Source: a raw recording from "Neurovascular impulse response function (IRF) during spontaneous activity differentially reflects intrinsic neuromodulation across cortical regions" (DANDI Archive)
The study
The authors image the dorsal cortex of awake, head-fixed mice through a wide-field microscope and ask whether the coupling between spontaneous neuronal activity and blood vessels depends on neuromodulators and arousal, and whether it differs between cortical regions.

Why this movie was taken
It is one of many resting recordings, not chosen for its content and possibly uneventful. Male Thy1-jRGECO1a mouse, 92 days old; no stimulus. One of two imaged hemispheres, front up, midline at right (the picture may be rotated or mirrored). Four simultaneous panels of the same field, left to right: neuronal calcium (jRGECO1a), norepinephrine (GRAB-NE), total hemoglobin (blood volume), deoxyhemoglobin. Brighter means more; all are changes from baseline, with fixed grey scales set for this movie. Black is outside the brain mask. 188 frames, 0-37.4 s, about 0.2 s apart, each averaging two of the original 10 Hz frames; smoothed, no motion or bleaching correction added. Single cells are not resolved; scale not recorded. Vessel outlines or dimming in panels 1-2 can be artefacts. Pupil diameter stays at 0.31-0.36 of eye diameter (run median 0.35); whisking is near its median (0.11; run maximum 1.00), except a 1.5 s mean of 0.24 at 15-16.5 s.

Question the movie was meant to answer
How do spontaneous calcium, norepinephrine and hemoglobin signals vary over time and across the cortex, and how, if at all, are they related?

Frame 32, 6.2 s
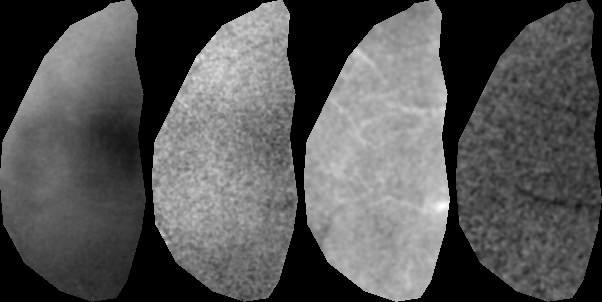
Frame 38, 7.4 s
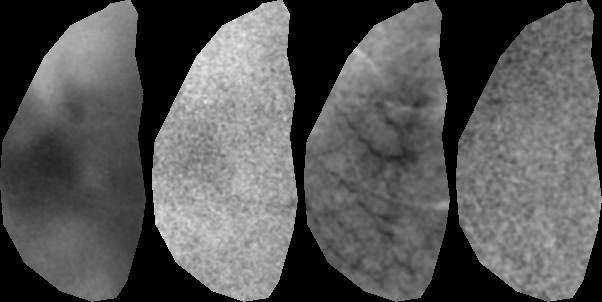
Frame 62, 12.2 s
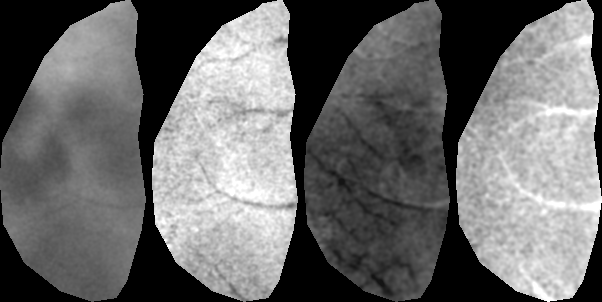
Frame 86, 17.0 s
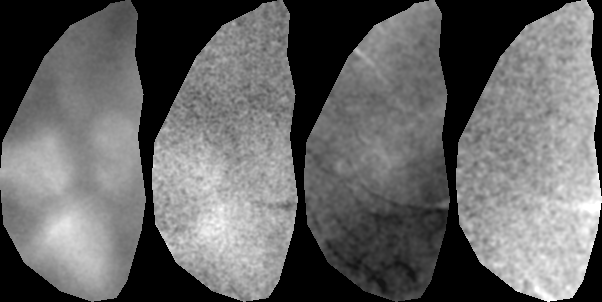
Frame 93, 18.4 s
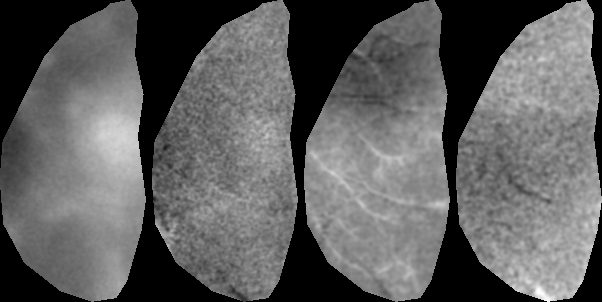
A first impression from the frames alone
The strongest focal pyramidal bursts get little surface-artery response, whether norepinephrine is low or high. The same lateral spot fires strongly at 4.2, 14.8, 29.8 and 34.0 s. The norepinephrine signal is low around the 4.2 and 34.0 s bursts and high around those at 14.8 and 29.8 s. A second or so later the lateral arteries are relaxing (5.2 s), still largely narrow (16.0 s), merely back near baseline (30.8 s) or only slightly filled (35.2 s). Note 14 suggested that high norepinephrine blunted the 29.8 s response, but the low-norepinephrine bursts argue for a lasting property of this site. Possible causes (inference) are bursts too small and brief to recruit a trunk artery, strong local inhibition, feeding arteries outside the view, or the steep lateral surface. Falling responses to earlier activity overlap the 4.2 s burst, so that case is confounded.

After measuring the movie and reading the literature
Bursting side cortex got half the blood response
In both recordings of one awake mouse, a patch of side cortex with strong brief bursts of nerve-cell activity gained only about half as much blood per unit of calcium signal as most of the cortex, with no sign that more norepinephrine made it worse, but two of three clips of a second mouse did not show this.

First, what went against the finding. Blood did rise after three of the four named bursts: total haemoglobin in the patch by 0.6-0.9 uM, and neighbouring artery pixels by 1.2-1.4 uM after two of them. The 14.8 s burst is weak, four strong ones were not listed, and the 4.2 s burst rides on a falling earlier response. Only 3 of 1202 patch pixels lie on a detected surface artery, so a dull artery picture is partly anatomy. A fixed property is not established: gain fell from 0.71 to 0.22 between halves of the movie, and two of three clips of a second mouse show normal gain.

What survives is narrower. A patch of lateral cortex fires strong brief bursts of pyramidal calcium, and its blood gain is about half the usual. With one whole-field response function, gain is 0.57 in the patch, 1.00 posterior and 0.70 in front. Of 23 other sites, none is lower here, and none is lower in the same mouse's second run, although the fit there is poor (r 0.34). Bursts matched in calcium area give a median gain of 0.45 (15 bursts) against 1.31 elsewhere. Burst-only gain is lower in one frontal site of 22, and the simple peak ratio in front, 0.41, is nearly as low.

More norepinephrine does not visibly make it worse. Over 15 lateral bursts the trend is the other way (rho +0.48, p = 0.07), and the continuous interaction is +0.06. But there is one slow norepinephrine cycle, and an additive constricting effect is compatible (-0.31 uM per SD). The norepinephrine panel tracks calcium at zero lag, partly perhaps by crosstalk, put at 3-9% in a closely similar microscope.

Frame averaging and smoothing act on all sites; clipping at 29.8 s makes the true gain lower still. Vessel pixels, blur, the curved edge and high calcium variance do not explain it alone. The 37 s excerpt remains a limit.

Seen: a low ratio of blood volume to calcium at one site in both clips of one mouse. Untested: why. Regional variation in neurovascular gain is the best account (60%); a larger calcium signal per spike is the main rival (25%). My earlier idea that brief bursts are selectively lost held in one of two clips (fast/slow 0.55, then 1.03) and is dropped.

The nearest opened paper reports regional differences in resting coupling in awake mice (PMC11792086), and the source record makes them its subject; the source paper was not found. What is left as new is one focal patch in one mouse.

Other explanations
1. Larger calcium signal per spike here (expression, background, focus), normal vessels: about 25%. For: highest calcium SD in this movie. Against: calcium SD is ordinary (14 of 23 sites lower) in the other run, with gain still low. Not excluded.
2. Edge curvature or poor haemoglobin sensitivity as sole cause: under 10%. Against: adjacent lateral edge 0.89-1.03; HbT SD at the site equals posterior in the other run (0.86, 0.87).
3. High NE blunts the bursts: not supported. Trend is the other way (rho +0.48, p 0.07); continuous interaction +0.06. But NE has a negative main effect (-0.31 uM per SD; front -0.37, posterior -0.09), so additive vasoconstriction is compatible. One slow NE cycle: low power.
4. Bursts too brief or small: not sufficient, since area-matched bursts elsewhere give more. Selective loss for brief bursts is seen in this movie (fast/slow 0.55, 0 of 23 lower) but not in the same mouse's other run (1.03).
5. Feeding arteries outside view or blood rising beside the site: possible; artery pixels beside it rose 1.2-1.4 uM after two bursts. Only partly testable.
6. Strong local inhibition: untested.
7. Overlap with falling earlier responses: explains most of 4.2 s, not the other three.

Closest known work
Nearest: PMC11792086 (opened, passages read): GCaMP and haemoglobin in awake resting mice; coupling differs over regions, motor and retrosplenial areas giving less HbO than sensory and visual. Same: regional gain differences at rest, lower front. Differs: sensory areas respond more there, auditory areas left out, no NE, no single focal bursts. Left as new: one focal lateral low-gain patch in one mouse, seen at low and high NE.
PMC10592480 (opened, passages): neural activity and HbT; states it does not comprehensively evaluate response consistency across regions.
PMC11177117 (opened, passages): closely similar two-sensor microscope with GRAB-ACh; jRGECO1a gives about 3-9% of the 470 nm signal; high covariance expected mainly physiologically.
PMC10923894 (opened, passages): noradrenergic ablation both attenuates and potentiates functional hyperaemia; different method.
PMC4922613 (not opened, abstract only): local and global haemodynamic components.

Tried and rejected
Processing: the movie averages 2 frames (10 to 5 Hz), smooths 1-1.5 px and clips. Averaging and smoothing apply to all sites, so cannot create a local low gain; clipping (86% of the patch at 29.8 s; 0.2-0.4% of pixels overall) hides calcium and makes true gain lower. The 37 s excerpt can mislead: it holds one slow NE cycle, few events, and gain changed between halves. The authors' haemodynamic correction and baseline were not checkable. The site was chosen for its bursts in this movie, but ranks lowest in the other run too. 
NE panel: NE follows calcium at zero lag everywhere (r 0.71-0.85); part may be optical crosstalk, so NE 'at' a burst is unreliable and pre-burst NE was used. 
Positive control: posterior r 0.96. Rejected: spatial blur, vessel pixels, edge alone, high calcium variance alone. Brief-burst selectivity rejected as repeatable: other run fast/slow 1.03. In the other run only 5 lateral bursts (median gain 0.38). Third mouse response peak 0.010 at 6 s: not used. Gain maps correlate 0.73 between halves and 0.53 between runs; overlapping discs, not independent.

